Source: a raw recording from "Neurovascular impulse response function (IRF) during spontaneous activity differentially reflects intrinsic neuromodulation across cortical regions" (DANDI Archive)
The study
The authors image the dorsal cortex of awake, head-fixed mice through windows over both hemispheres and test whether the coupling between spontaneous neuronal activity and haemodynamics depends on neuromodulation.

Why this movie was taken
It is one of many resting-state recordings, not chosen for its content; no stimulus was given. The mouse is a female Thy1-jRGECO1a with a GRAB-NE sensor and EEG electrodes. Left: neuronal calcium (jRGECO1a). Middle: norepinephrine (GRAB-NE). Right: total haemoglobin (blood volume, from reflectance). All show the same field, anterior up (the picture may be rotated or mirrored); black is outside exposed cortex. Grey levels show change from each pixel's clip median (brighter is more), so resting levels are lost. The 54 s excerpt has 181 frames, 0.3 s apart; in the middle and right panels every second frame is interpolated. Images are smoothed; single cells are not resolved. Fluorescence was corrected for haemoglobin absorption, but vessel artefacts can remain; motion and bleaching were not corrected for this clip. Spatial scale is not recorded. Separately logged: body movement was largest at about 34-38 s; pupil diameter was smallest at about 16-22 s and largest at about 36-42 s.

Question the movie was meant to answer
How do calcium, norepinephrine and blood volume vary across cortex and relate to one another as arousal changes spontaneously?

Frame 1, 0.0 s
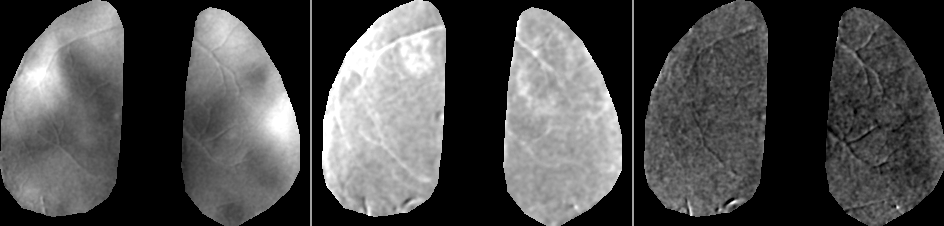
The system is the dorsal cortex of an awake mouse, in both hemispheres. In Thy1 lines jRGECO1a sits mainly in pyramidal neurons, so its signal pools calcium from many somata, dendrites and axons. GRAB-NE reports norepinephrine, which locus coeruleus axons release widely across cortex as arousal rises. Total haemoglobin follows the volume of blood in pial and parenchymal vessels. In other work, local activity dilates arterioles with a lag of about a second, while norepinephrine can constrict them through adrenergic receptors, so blood volume need not simply mirror calcium. The recording probes how these three relate as arousal drifts without a stimulus.

At this moment pyramidal activity is regional: calcium is well above its median in a lateral patch of each hemisphere, probably sensorimotor cortex, and lower in much of the medial and posterior cortex. The patches are only roughly mirror-symmetric. GRAB-NE is raised more evenly, by about 2% in the left-hand hemisphere and 1% in the other, but a level relative to the clip median cannot report absolute noradrenergic tone. Blood volume is well below its median everywhere, so reduced haemoglobin absorption could raise GRAB-NE too, and the bright vessel outlines point that way. Blood volume shows no matching lateral patches. It is lowest in the right-hand hemisphere, where the paired edges of the pial vessels suggest slight movement. One frame cannot reveal lags.

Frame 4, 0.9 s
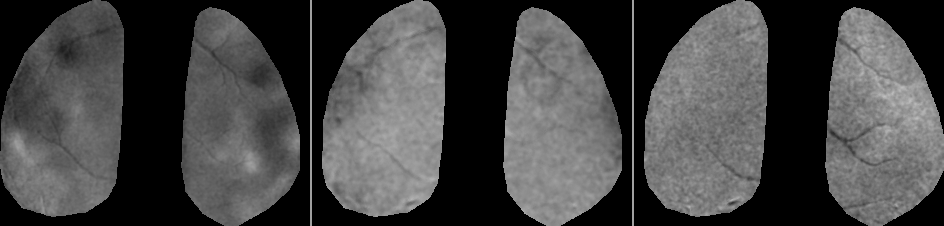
Pyramidal activity is shifting between cortical regions within fractions of a second. In the left-hand hemisphere, the lateral active patch spreads posterolaterally by 0.3 s. By 0.6 s lateral calcium in both hemispheres has dropped below its median while more medial cortex is relatively active, and by 0.9 s only small posterolateral foci remain. This could be a travelling wave or areas activating in turn. The rough bilateral match suggests callosal or shared thalamic drive.

Norepinephrine signal falls across both hemispheres, most clearly after 0.6 s. Reduced locus coeruleus release with reuptake is possible, but pial vessels flip from bright to dark as blood volume rises, so residual haemoglobin absorption probably contributes.

Blood volume is rising in every region. It rises first in the right-hand hemisphere's lateral cortex, which is back at its median by 0.6 s, after the strong calcium there at 0.0-0.3 s, while central cortex on that side is still low. That early local lead fits delayed arteriolar dilation. The spread of the rise to areas that had not been active suggests that a systemic change, such as pressure or breathing, adds to it.

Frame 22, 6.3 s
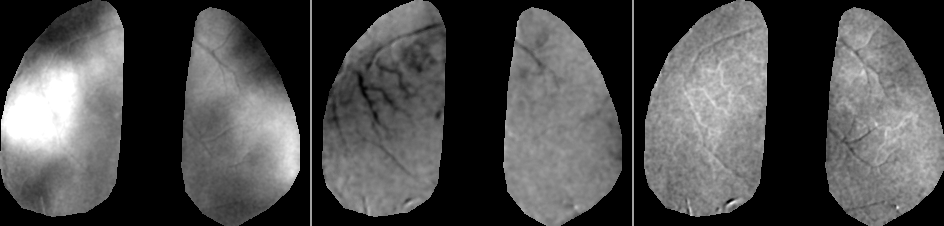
Pyramidal cells fire repeated regional bursts broken by deep silences, and the blood supply answers the later ones in place. At 2.4 s lateral cortex bursts on both sides; at 3.0 s frontal and lateral cortex is deeply silent; at 3.3 s an intense lateral focus, probably somatosensory, returns in the left-hand hemisphere with a weaker one opposite. The left-hand lateral patch fires again at 4.2-4.8 s. Activity is more medial at 5.1-5.4 s while the first patch dims, and at 6.3 s both areas fire together while frontolateral cortex stays low. Such alternation suggests population up- and down-states rather than sustained activation.

Blood volume peaks briefly across both hemispheres at 1.2 s and falls by 2.4 s. It then stays low until 5.4 s, especially on the right-hand side. By 6.0 s it rises in left-hand central and right-hand lateral to posterolateral cortex, the territories active at 5.1-5.4 s, with branching pial vessels standing out. This delay of nearly a second and the matching places fit arteriolar dilation.

GRAB-NE mirrors these swings: lowest as blood peaks at 1.2 s, high at 2.4 s, and falling by 6.0 s, more in the left-hand hemisphere. Noradrenergic effects could contribute, but the dark branches match the filling ones, so the late drop is not reliable evidence of norepinephrine loss.

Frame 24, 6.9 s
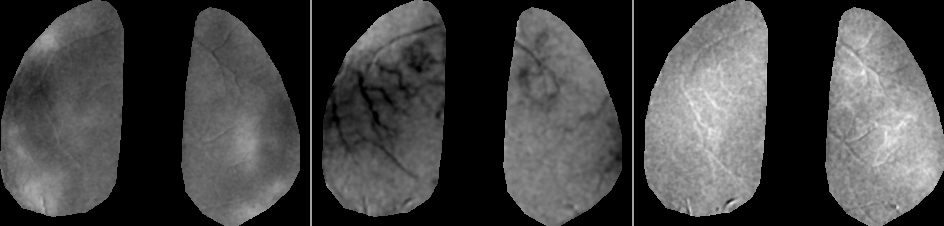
The lateral burst ends almost at once in both hemispheres while the blood supply keeps rising. The left-hand lateral patch falls from its peak to below its median between 6.3 and 6.6 s. In Thy1 lines jRGECO1a fluorescence halves within about 0.11-0.18 s (PMC6181368), so a complete loss within 0.3 s means the pyramidal population stopped firing together, perhaps through recruited inhibition or a network down-state. A narrower, more medial zone outlasts the burst in the right-hand hemisphere but fades by 6.9 s, when weak posterolateral foci appear on both sides. This resembles the 0.3-0.9 s sequence, so activity may be following a preferred route between areas.

Blood volume is higher at 6.9 s in both hemispheres, with filled branches still prominent, as expected if dilation outlasts the activity that triggered it.

GRAB-NE is darkest along vessels at 6.9 s, after lightening at 6.6 s, so the net drop is probably partly haemoglobin absorption rather than a clean fall in norepinephrine.

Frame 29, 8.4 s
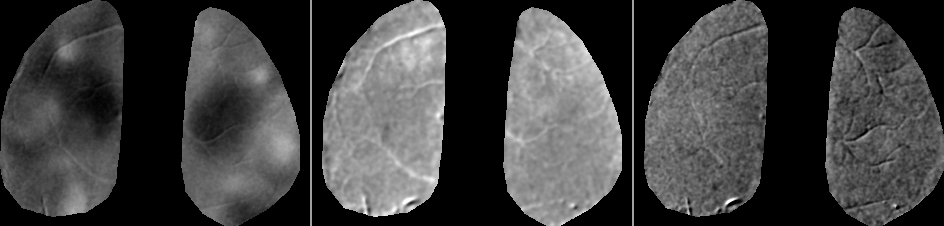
Pyramidal cells fire another burst, which this time begins in frontolateral cortex. Activity builds there from 7.2 to 7.5 s, strongly in the left-hand hemisphere and as a smaller focus opposite. By 7.8 s it has spread back into lateral, probably somatosensory, cortex in the left-hand hemisphere while the frontolateral cells are still active; opposite it forms an oblique band toward the midline. By 8.4 s medial cortex is deeply quiet on both sides, and lateral to posterolateral foci remain, mainly in the right-hand hemisphere. The bilateral silence probably reflects shared withdrawal of excitation or recruited inhibition. The frontal start weakens my idea of one preferred route.

Blood volume stays high through 7.2 s, then drops in both hemispheres, even during the new burst. The vessels are probably recoiling from the earlier dilation, too soon to answer this burst.

GRAB-NE signal is lowest at 7.2 s, then rises across tissue as blood volume falls. Norepinephrine release could be constricting arterioles, but the rise has no clear lead and the dark vessels fade or turn bright, so haemoglobin absorption probably explains part of it.

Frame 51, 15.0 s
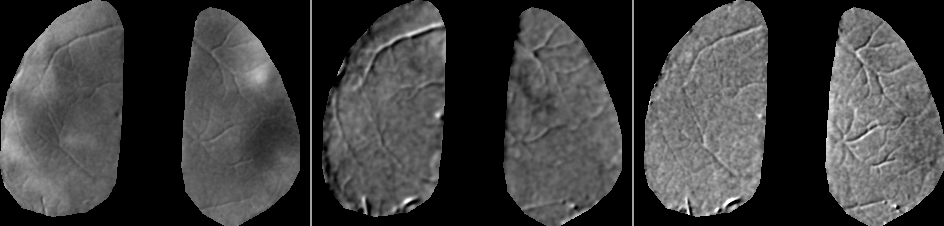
Pyramidal cells keep cycling between regional bursts and quiet spells, with medial cortex tightly matched across the hemispheres and lateral cortex much less so. At 9.0 s central and medial cortex bursts on both sides while frontolateral cortex is silent. At 10.5 s almost the whole field falls silent, leaving a small left-hand frontal focus, and at 10.8 s frontolateral cortex fires on both sides. By 11.7 s activity is medial in the left-hand hemisphere but lateral opposite, and at 12.9 s an intense left-hand lateral burst has no clear lateral counterpart. Shared drive may therefore dominate in medial cortex, while local recurrent excitation starts some lateral bursts. At 13.8 s activity is broad, with posterolateral foci on both sides and an intense posterior focus in the right-hand hemisphere; by 15.0 s it has largely subsided.

Blood volume is low at 13.8 s and near its median at 15.0 s, highest in right-hand central cortex. Arterioles dilating about a second after the broad activity could contribute, but the rise is widespread and the paired vessel edges show slight brain movement.

GRAB-NE signal opposes blood volume, high at 11.4 and 13.8 s and low at 15.0 s. Falling norepinephrine could relax vessels as the pupil nears its minimum, but residual haemoglobin absorption would give the same opposition.

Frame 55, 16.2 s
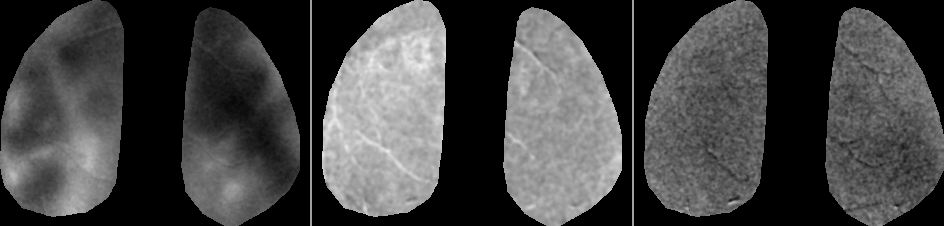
Pyramidal cells fire a lateral burst that dies within about half a second, followed by weaker activity further back. A small frontolateral focus in the right-hand hemisphere at 15.0 s gives way by 15.3 s to intense lateral, probably somatosensory, activity in the left-hand hemisphere and a broader lateral zone opposite. At 15.6 s the burst spreads frontally and medially in the right-hand hemisphere but stays lateral in the left, and by 15.9 s it has collapsed on both sides. By 16.2 s frontal and central cortex in the right-hand hemisphere is deeply quiet, while posterior and posteromedial cortex, perhaps visual or retrosplenial, is modestly active on both sides. The gap between them suggests a burst, a down-state and then a separate recruitment rather than one travelling wave.

Blood volume falls across both hemispheres by 15.6 s and stays low, while paired vessel edges fade. Such a fast, uniform drop is quicker than local arterioles usually relax and suggests a pressure or breathing fluctuation.

GRAB-NE signal climbs through 16.2 s, with bright vessels. Because the pupil is near its minimum, reduced haemoglobin absorption is at least as likely as norepinephrine release.

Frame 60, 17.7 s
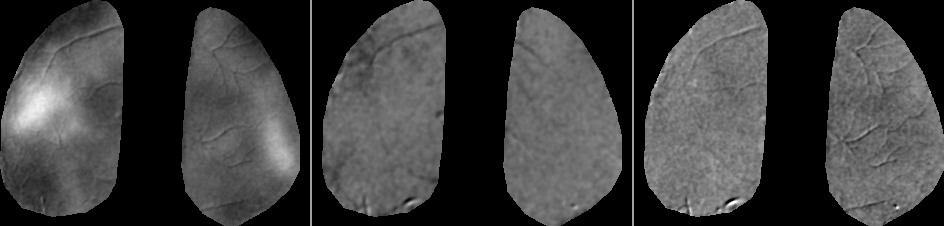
Pyramidal cells end one burst and build the next, again from front to back. At 16.5 s frontolateral cortex in the left-hand hemisphere is deeply quiet while posterolateral and medial cortex is active. By 16.8 s that silence has lifted into a modest frontolateral focus. A separate lateral, probably somatosensory, focus appears at 17.4 s and grows into an intense patch by 17.7 s, when a posterolateral band ignites opposite. As at 7.2-7.8 s, frontolateral activity precedes the lateral burst, perhaps through corticocortical excitation, though the separate focus suggests successive recruitment rather than a smooth wave. With the pupil near its minimum, such cycling fits a low-arousal cortex.

Blood volume rises from 17.1 s across both hemispheres, before the lateral burst peaks, so that burst cannot be its main trigger. Delayed dilation after the 15.3-16.5 s activity is possible, but the returning paired vessel edges, as at 15.0 s, again suggest movement or breathing.

GRAB-NE signal falls in step, so haemoglobin absorption or movement could explain it as well as declining norepinephrine.

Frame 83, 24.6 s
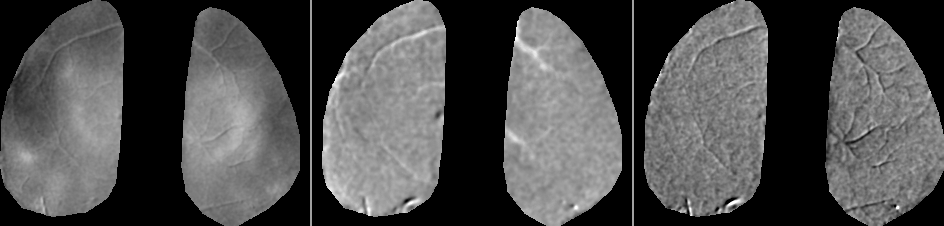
Pyramidal cells keep cycling between regional bursts and silence, and the blood supply shows clear local coupling in the right-hand hemisphere. An oblique fronto-central band fires on both sides at 18.3 s, posterolateral foci at 19.8 s, and medial and posterior cortex at 20.7-21.0 s while frontolateral cortex is deeply quiet. At 22.8 s an intense lateral burst fills left-hand cortex alone, with the right-hand lateral cortex silent; at 24.6 s activity is central and medial on both sides.

Blood volume in the right-hand hemisphere rises in a frontolateral band at 19.2 s, 0.9 s after the calcium band there. Its central territory is emptiest at 20.4 s, then fills between 21.0 and 21.6 s, about 0.9 s after the medial burst. These matched places and delays fit local arteriolar dilation better than the earlier uniform swings did.

GRAB-NE signal is low at 21.0-22.2 s, recovers by 22.8 s and is modestly raised at 24.6 s, after the pupil minimum. Blood volume stays near its median from 22.8 to 24.6 s, so the later rise is not paired with constriction. At 21.0 s both signals are fairly low, so absorption alone probably does not explain GRAB-NE.

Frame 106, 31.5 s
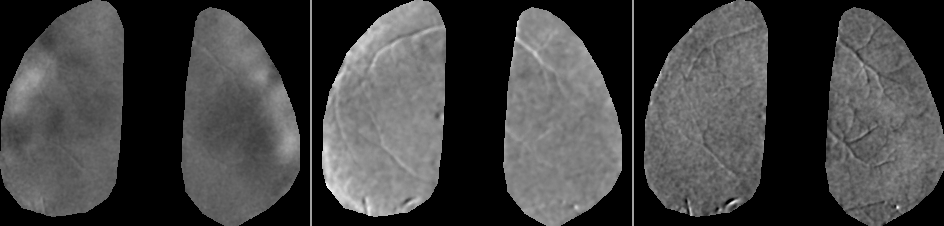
Pyramidal activity withdraws from medial cortex and then continues as brief lateral bursts separated by quiet. The central and medial activity of 24.6-24.9 s has collapsed by 25.8 s. At 26.1 s an intense lateral to frontolateral burst fires in the left-hand hemisphere, with a weaker one opposite, and the field is subdued until medial and posterolateral cortex, mainly left-hand, becomes active at 27.9-28.2 s. Lateral, probably somatosensory, foci flash at 29.1-29.4, 30.3-30.6 and 31.5 s, with clear gaps at 29.7 and 31.2 s, so the cells burst rather than fire steadily. After 26.1 s the swings are smaller than before, perhaps because large synchronous events weaken as arousal climbs.

Blood volume is raised centrally on both sides at 25.2 s, within about half a second of the medial burst, and persists in right-hand central cortex at 25.8 s, fitting local arteriolar dilation. GRAB-NE is dark there too, so absorption still contaminates it.

From 28.8 to 31.2 s blood volume falls in both hemispheres despite the lateral bursts. GRAB-NE meanwhile fluctuates around its median instead of rising steadily, as absorption alone would predict. Noradrenergic constriction is possible, but no sustained rise in GRAB-NE supports it.

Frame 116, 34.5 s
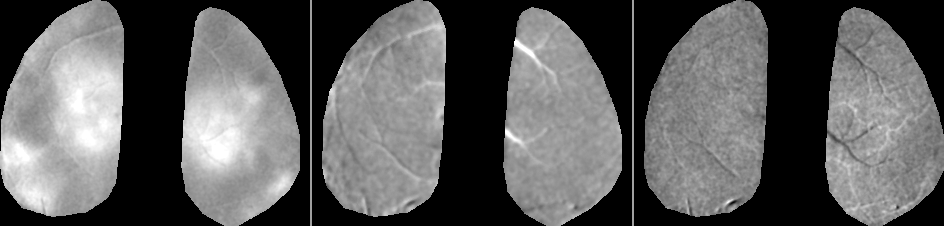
Pyramidal cells switch from lateral bursts to strong, bilaterally matched activity in central and medial cortex, with posterolateral foci. This pattern appears at 32.1 s and persists at 32.4 s, when the left-hand posterolateral foci brighten further. It gives way to frontolateral foci at 33.0 s and returns more strongly at 34.5 s. The return coincides with the logged movement, so it probably includes limb sensorimotor activity; the 32.1 s burst could be preparatory or spontaneous. These large swings contradict my idea that synchrony was weakening as arousal climbed.

Blood volume rises to a peak at 33.0 s, highest in central cortex and about a second after the first burst there, then drops by 33.6 s. Local arteriolar dilation probably contributes, but so rapid a reversal suggests a pressure change too.

GRAB-NE signal dips at 33.0 s, with dark frontomedial patches on both sides, then rebounds. Blood volume is raised throughout, favouring absorption over norepinephrine loss. At 34.2-34.8 s GRAB-NE is as high as at 31.2 s or higher in most tissue, although blood volume is now higher, the reverse of what absorption predicts. Norepinephrine may therefore be rising as the pupil widens, though movement and altered oxygenation could also lift the signal.

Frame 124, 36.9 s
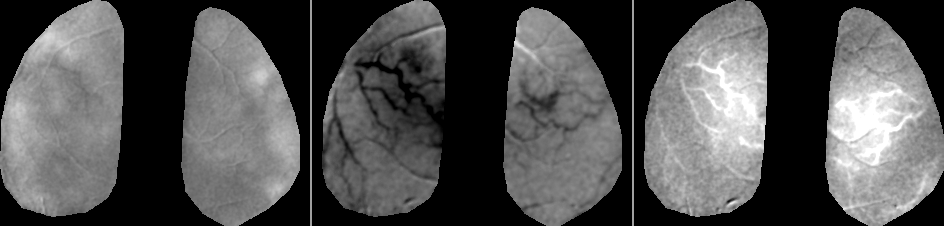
Pyramidal cells sustain a matched burst during the logged movement, and their arterioles answer locally. Calcium is highest in central and medial cortex from 34.5 to 36.0 s, at about 8-9%, but lateral and frontolateral cortex also rises well above its median, so movement recruits the whole dorsal cortex. The central peak fades by 36.6 s, yet at 36.9 s calcium is still some 2% above its median almost everywhere, highest frontolaterally and laterally. This probably reflects limb sensorimotor drive on a broadly raised state.

Blood volume rises in the central territories, first in branching pial vessels at 35.4 s, then also in the tissue between them by 36.6 s, as calcium fades. This lag, overlap and persistence make it the clearest functional hyperaemia so far; movement alone would not fill these territories selectively. Frontal cortex dips below its median at 36.0 s on both sides although its neurons are active, and GRAB-NE jumps there at the same moment. Norepinephrine could be constricting frontal vessels, or the loss of blood could simply have unmasked the sensor.

GRAB-NE darkens along the filling branches and in medial tissue, so haemoglobin absorption probably dominates there and may mask any norepinephrine rise as the pupil nears its maximum. The frontomedial dark spots do not sit exactly on peak blood volume, so absorption may not explain them fully.

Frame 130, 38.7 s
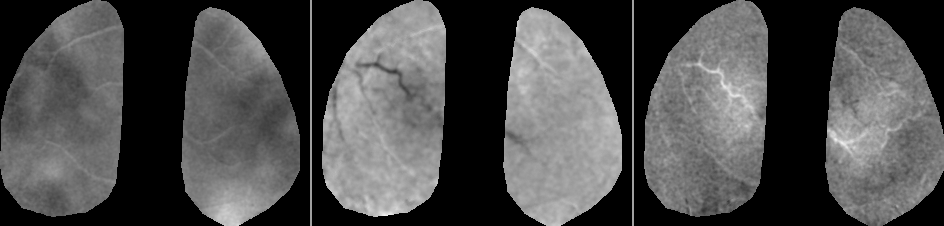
The movement-linked hyperaemia is now draining away. Blood volume stays high in central and medial cortex until about 37.8 s, nearly two seconds after the sustained calcium burst weakened. It then falls, first in posterior and lateral tissue and fine branches, while a main pial branch on each side remains filled. The territories shrink in place, as expected if local dilation is reversing as its neuronal drive ends.

GRAB-NE signal is lowest at 37.2 s and brightens broadly by 38.7 s. Clearing absorption explains part of this, especially along the fading vessels. However, GRAB-NE recovers by about 1% between 37.2 and 37.8 s, while blood volume is still on its plateau, so falling blood volume cannot explain that first step. Norepinephrine may be rising, consistent with the large pupil, though a change in blood oxygenation could do the same. The 38.7 s map is interpolated, so bright tissue over blood still present there is not independent evidence.

Pyramidal cells return to scattered bursts on a raised background: lateral activity at 37.2 s, posterolateral foci at 37.5 s and bilateral lateral activity at 38.1 s. Only by 38.7 s is most cortex back near its median, with posterior, perhaps visual, activity in the right-hand hemisphere.

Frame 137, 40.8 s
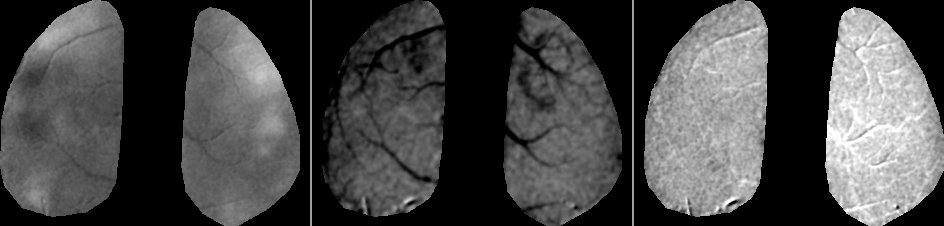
The movement-linked hyperaemia finishes draining by 39.6 s, when the last pial branches have faded. Blood volume then rises by 40.8 s in both hemispheres, about twice as much in the right-hand one. Pyramidal cells had fired modest lateral to posterolateral activity at 39.3-39.6 s, so delayed dilation is possible, but the rise covers the whole field and vessels gain paired edges, favouring a pressure surge with slight brain movement.

GRAB-NE signal is high from 39.0 to 40.2 s. At 40.2 s it is still about 1.6% above its median although blood volume has returned to its own median, so low absorption alone does not account for it, and strong noradrenergic tone near the pupil maximum fits. It then collapses by 40.8 s. Transmitter clearance and sensor unbinding would probably be slower. Yet it falls in both hemispheres despite unequal blood volume, and vessels darken by 40.2 s, also in the calcium signal, before most of the blood rise. Oxygenation, movement or imperfect correction may contribute. The frontomedial patches flip from bright to dark in place, so local sensor expression or optics may exaggerate swings there.

By 40.8 s pyramidal activity is frontolateral on both sides, with a lateral focus in the right-hand hemisphere.

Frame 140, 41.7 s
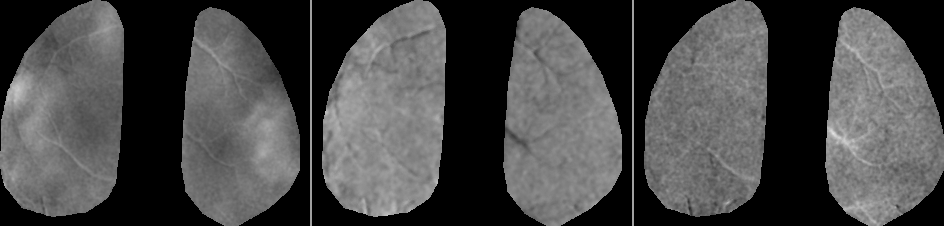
Pyramidal cells hand activity from frontolateral to lateral and posterolateral cortex in both hemispheres, again from front to back. By 41.1 s the frontolateral activity has shrunk and lateral cortex in the left-hand hemisphere is quiet. A frontolateral focus appears there at 41.4 s, and by 41.7 s it has given way to a strong lateral, probably somatosensory, patch, with a broad posterolateral patch opposite. Right-hand frontolateral cortex is now quiet, which fits successive recruitment followed by inhibition.

Blood volume falls across both hemispheres within 0.9 s, the paired vessel edges soften, and only a few pial branches stay filled. So brief and widespread a rise and fall favours pressure or movement over dilation after the 39.3-39.6 s burst.

GRAB-NE signal recovers as blood volume falls, and the dark frontomedial patches fade. Its collapse was therefore probably not a real loss of norepinephrine, though renewed release remains possible. Vessels turn bright in the calcium signal while some are still filled, suggesting imperfect haemoglobin correction.

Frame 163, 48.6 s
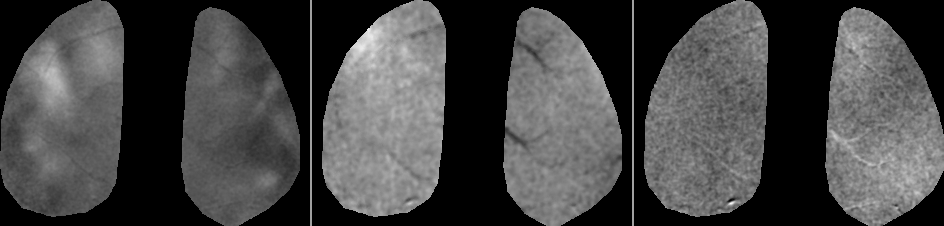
Pyramidal cells keep producing strong regional bursts, and their blood supply twice answers locally. Intense lateral bursts fire in both hemispheres at 42.0-42.6 s before near-quiet at 42.9 s. Calcium surges in left-hand lateral cortex at 44.1 s, with only a weak right-hand posterolateral counterpart, then spreads by 45.0 s to matched central and medial territories, during a second, smaller bout of logged movement. At 46.2 s lateral and frontolateral cortex dominate in the left-hand hemisphere; by 46.8-47.1 s medial cortex is deeply silent. Intense posterolateral activity in the right-hand hemisphere at 47.4 s accompanies frontolateral silence on both sides, probably inhibition or a down-state.

Blood volume peaks centrally at 45.6 s, within about a second of the medial burst, and stays high in right-hand branches at 46.2 s, then falls below its surroundings there by 47.4 s. By 48.0 s it is raised in right-hand posterolateral cortex, following that side's burst, and remains so at 48.6 s. Local arteriolar dilation fits both.

GRAB-NE signal peaks at 45.0 s with blood volume at its median, then collapses by 45.6 s as vessels fill, repeating the 40.2-40.8 s pattern. The peak could be movement-linked norepinephrine, but so steep a fall looks partly optical. GRAB-NE is lower at 47.4 s than at 45.0 s despite less blood, so norepinephrine may really have declined; oxygenation or movement remain alternatives.

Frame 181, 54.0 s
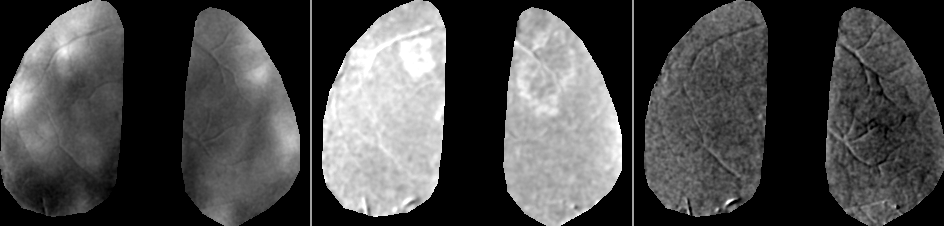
Pyramidal cells pass from quiet through one broad, matched burst to separate lateral foci, and the blood supply again answers partly in place. At 49.2-49.5 s calcium is low, deepest in right-hand central cortex. By 51.0-51.3 s central and medial cortex is active on both sides, together with frontolateral and posterolateral cortex, during another small bout of logged movement. By 54.0 s activity is lateral and frontolateral in both hemispheres, while left-hand posterior cortex is quiet.

Blood volume, already raised broadly at 50.4 s before that burst, falls elsewhere but stays high in right-hand central cortex at 52.2 s, 0.9 s after the medial activity, suggesting local dilation. It is low everywhere by 54.0 s. So uniform a fall suggests pressure or constriction across cortex; the paired vessel edges add slight movement.

GRAB-NE signal swings with these changes: slightly low at 50.4 s, high at 52.2 s, low again at 52.8 s, then surging by 54.0 s as blood volume falls. Norepinephrine release is possible, but bright vessels implicate absorption, and the sharp frontomedial patches brighten where they darkened before. This supports local sensor expression or optics over focal release. Across the clip, local calcium–blood coupling is clearer than any norepinephrine effect.

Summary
Pyramidal cells across dorsal cortex fire in regional population bursts; local activity recruits arterioles about a second later, while locus coeruleus norepinephrine can constrict them. Throughout the movie, activity cycled between lateral, probably somatosensory, frontolateral, posterolateral and medial cortex. It often ended in deep regional silence, as at 3.0, 8.4 and 10.5 s, probably through inhibition or a down-state. Medial bursts were usually matched across hemispheres; lateral bursts often were not. During the logged movement the whole dorsal cortex rose, most in central and medial cortex, from 34.5 to 36.0 s; smaller matched medial bursts accompanied the weaker movements near 45 and 51 s. Blood filled central pial branches from 35.4 s and the tissue between them by 36.6 s, and drained by 39.6 s. Smaller local responses followed at 6.0, 19.2, 21.6, 25.2, 45.6 and 48.0 s. Blood volume also swung almost uniformly, as at 1.2 and 40.8 s. Visible brain shifts did not track these swings, so pressure, breathing or overall vascular tone is likelier than movement. GRAB-NE fell as blood volume rose, with no lead, which obscures much of its norepinephrine reading.

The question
Partly. Calcium was the most regional signal: about half its variance was shared across the field, against roughly 70% for blood volume and 77% for GRAB-NE. Local blood volume followed local calcium best at 0.9-1.2 s. GRAB-NE opposed blood volume at zero lag (r about -0.7), and locally it darkened some 0.6 s after blood rose, the wrong order if norepinephrine were driving those fast changes. Two other recordings of this mouse show the same; one with a sensor that cannot bind norepinephrine, in another mouse, does not, so residual absorption or oxygenation particular to this mouse is likely but unproved. With the part shared with blood volume removed, GRAB-NE rises with the pupil, highest at 34-40 s, and at 40.2 s it is high with blood volume at its median. This fits norepinephrine, but the mutant sensor also brightened with movement and pupil, and in other work GFP signals explain much of the GRAB-NE response (PMC12119086). Large calcium bursts occurred with both small and large pupils. This movie cannot show whether norepinephrine constricts vessels or changes coupling.

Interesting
1. Frontolateral activity preceded lateral bursts at 7.2-7.8, 16.8-17.7 and 41.1-41.7 s, but this is not a general rule. Outside the main movement, frontolateral cortex was clearly active in the 0.6 s before only 4 of 19 left-hand lateral bursts, and the two areas correlate best at zero lag. Many bursts last one frame, so faster order is hidden. Test lags at the full 10 Hz or faster, then silence frontolateral cortex optogenetically.

2. After movement, posterior and lateral tissue and fine branches emptied before a main pial branch on each side (38.4-38.7 s). Feeding arterioles might relax longer than the microvessels, or the large branches may simply show more contrast. The order is fairly clear here, but its mechanism is not. Two-photon diameter measurements along identified vessels would test it.

3. Sharp frontomedial GRAB-NE patches, ring-shaped in the right-hand hemisphere, recur at fixed sites, bright at 0.0 and 54.0 s and dark around 40.8 s. They sit in the same places in other recordings of this mouse, and similar rings appear in the mutant-sensor mouse. They therefore probably mark local sensor expression or optics, not focal noradrenergic release. Sensor histology at these sites would show which.

